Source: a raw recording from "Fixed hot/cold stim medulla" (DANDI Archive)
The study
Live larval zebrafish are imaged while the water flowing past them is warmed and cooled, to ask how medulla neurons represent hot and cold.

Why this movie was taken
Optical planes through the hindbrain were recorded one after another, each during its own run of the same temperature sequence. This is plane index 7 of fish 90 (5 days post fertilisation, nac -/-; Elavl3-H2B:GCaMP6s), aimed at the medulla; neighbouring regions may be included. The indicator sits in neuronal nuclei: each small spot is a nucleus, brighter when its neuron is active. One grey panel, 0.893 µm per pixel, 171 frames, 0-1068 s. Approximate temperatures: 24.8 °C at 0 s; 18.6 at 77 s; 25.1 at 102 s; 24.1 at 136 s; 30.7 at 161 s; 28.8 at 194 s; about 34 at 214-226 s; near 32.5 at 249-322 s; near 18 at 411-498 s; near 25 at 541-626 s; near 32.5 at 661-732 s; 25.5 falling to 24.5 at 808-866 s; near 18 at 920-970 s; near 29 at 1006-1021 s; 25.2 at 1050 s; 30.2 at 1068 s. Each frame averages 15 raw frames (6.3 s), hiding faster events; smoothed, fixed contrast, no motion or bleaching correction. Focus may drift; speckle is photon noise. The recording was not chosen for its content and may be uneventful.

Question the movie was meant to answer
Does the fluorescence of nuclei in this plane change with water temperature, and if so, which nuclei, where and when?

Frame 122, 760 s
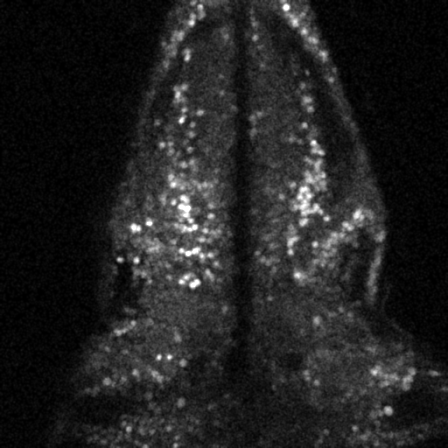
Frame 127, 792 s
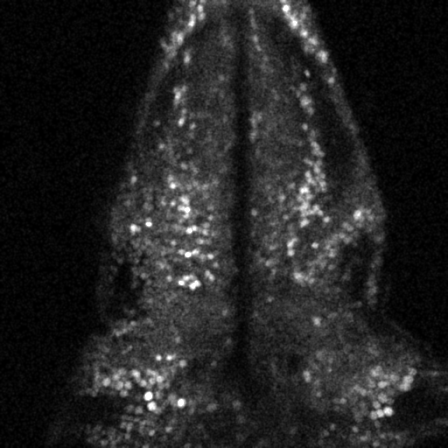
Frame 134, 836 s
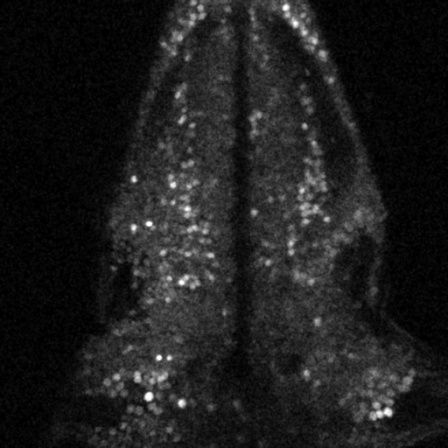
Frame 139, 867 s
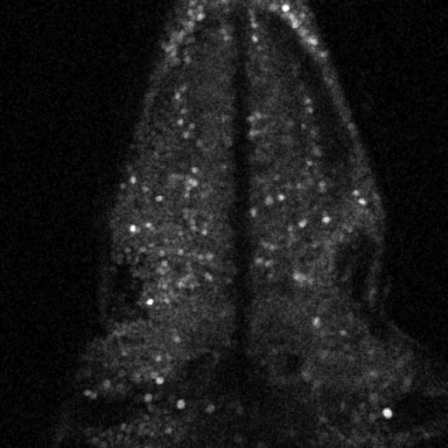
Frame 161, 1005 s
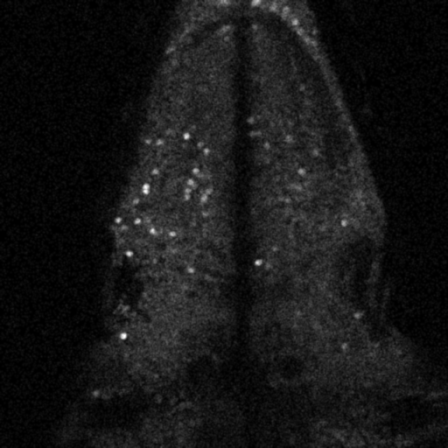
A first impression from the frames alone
Cold patch stays silent during cooling from heat to 25 °C but lights up below 25 °C. Frames: as the water falls from about 32.5 to 25.5 °C (732-808 s) the patch does not form, and only faint nuclei are there at 823-854 s. When cooling continues below 24.5 °C, several patch nuclei are already bright at 880 s, and the patch is dense by 911 s. In the earlier long cooling (322-411 s) it also appeared only late, around 396-421 s. Inference: the patch probably reports entry into an absolute cold range rather than cooling as such. The partial fading in the holds would then be adaptation of a cold signal. The movie contains this control, but the notes did not use it to separate cold from cooling.

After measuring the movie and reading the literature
Cold patch turns on gradually below 26 °C
In one young zebrafish, 8 of 8 selected hindbrain nuclei stay quiet while hot water cools to about 28 °C and brighten gradually from about 26 °C down to 18 °C, which fits a cold-range signal better than a cooling-rate signal; whether rewarming actively silences them cannot be told from a 12-second timing error.

Two needed tests could not be run: a 3D focus correction and a direct measurement of temperature at the fish. One test that could be run went against my earlier reading, that rewarming actively silences these cells. Moving the logged temperature by 12 s removes the cooling/warming difference in the main movie (0.98 to -0.04) and nearly so in plane 8 (0.79 to 0.12).

What is seen is narrower. A small cluster on the left of the hindbrain, beside a dark pocket, brightens in cold water. Of 20 nuclei picked from the first cooling, 12 also brighten in heat at their positions, by overlap in depth or truly, and were set aside. The remaining 8 of 8 are quiet at 735-790 s and 8 of 8 are bright at 900-945 s. Between those times the change is gradual: 0.27 at 27.3 °C, 0.73 at 25.3 °C, 1.12 at 21.6 °C, 2.16 at 19.4 °C. Seven of 8 are already up at 835-864 s, so the first reader's boundary at 25 °C is too sharp, although local background contributes.

The slow first ramp does not explain the quiet. The 322-411 s descent is faster and also quiet until about 27 °C, and 0 of 8 nuclei respond when water cools from 29 to 25 °C at 1024-1049 s. The signal lasts through nearly 90 s at a steady 18 °C. Together these favour a cold level over a fast cooling signal. The first reader's direction is therefore supported, though history or timing must be added: cooling exceeds warming at 20-24 °C in 8 of 8 nuclei.

Processing matters. Frames average 6.3 s, which hides fast transients and adds a few seconds of timing error, about half of what would be needed. The temperature log used is a set of approximate straight segments. Focus drifts with temperature history. The section on the quiet ramp best matches plane 8 at times close to those when plane 8 shows the patch lit, so cells were probably in view, but single nuclei were not followed in depth.

Repetition is partial. The patch recurs in plane 8 (quiet 5 of 6, on 5 of 6). Among whole-plane cold-only nuclei of fish 89, 153 of 188 are quiet at 735-790 s in plane 15, but only 134 of 209 in plane 10, falling to 74 of 209 by 770-804 s, against a common 25 °C threshold.

The nearest opened paper, PMC10624821, describes level-coding cold neurons in flies. What is left as new is a place and an onset temperature in one zebrafish.

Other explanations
1. Absolute cold plus a 12-16 s timing offset: equals the best fit in the two patch movies. It does not by itself explain activity at steady 25 °C after heat but not after cold (7 of 8 nuclei; plane 8 only 2 of 6), which background and focus partly explain. 35%.
2. Absolute cold plus true direction or history dependence: best fit in fish 89. 40%.
3. Adaptation to recent temperature without an absolute level: R2 0.84 on all data, but 0.22 when trained on the second half and tested on the first. Fish 89 plane 10, already 0.69 at 27 °C and falling to 0.33 in the 25 °C hold, favours it in that plane. 15%.
4. Pure cooling rate: R2 0.74 on all data, 0.66 and 0.62 across halves; not far below level alone (0.75, 0.69, 0.77) because the fitted version integrates over 150 s. A fast rate code is contradicted by the sustained 18 °C signal. 3%.
5. Focus drift: real (patch correlation 808-835 s with 882-900 s 0.49; 882-900 s with 545-620 s 0.73). Main at 770-866 s best matches plane 8 at 866-900 s (0.68-0.80), and plane 8 shows the patch lit at 882-920 s. But the match at 740-770 s is weaker (0.55-0.66) and this does not follow individual nuclei. 7% as main cause.
6. Temperature dependence of GCaMP: could dim, not produce rises of this size in selected nuclei.

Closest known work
Nearest opened: PMC10624821 (passages), Drosophila. It describes non-adapting TPN-II neurons scaling with absolute temperature in the cold range, and cites cold-receptor terminals with both persistent level-dependent and transient cooling responses. Same level-and-change mixture; differs in animal and in single-cell electrophysiology.

PMC13171105 (opened, passages): mouse cold-selective lamina I projection neurons, with Trpm8 input. Same cold selectivity; no matching long-ramp test in the passages read.

PMC4843090 (opened, passages): review; insect cold neurons excited by cooling and inhibited by warming.

PMC8374708 (abstract opening only): lamina I imaging in mouse. PMC6078794 could not be opened.

Left as new: only the location, a small patch in larval zebrafish hindbrain, and its onset near 26-25 °C in one fish.

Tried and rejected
My own first reading, that direction gating was shown and probe lag unlikely: withdrawn after a check, because a 12-16 s lag does the same job in both patch movies. Whole-ROI mean: contaminated by heat-responsive nuclei. All 20 seeds unfiltered: 1.09 at 735-770 s, that is not silent; 12 of 20 respond in heat and depth overlap cannot be separated from true dual responses. Plane 8 cold nuclei (12) transferred to the main movie: 0.98 (median 0.74) at 740-770 s but 1.54 in heat, so contaminated, and no independent proof of silence. Plane 10 as a focus reference: correlation only about 0.1. Heat nuclei as a lag control: slow, mixed onset; does not settle lag. Not possible here: 3D registration, a probe beside the fish, randomised equal-rate ramps.

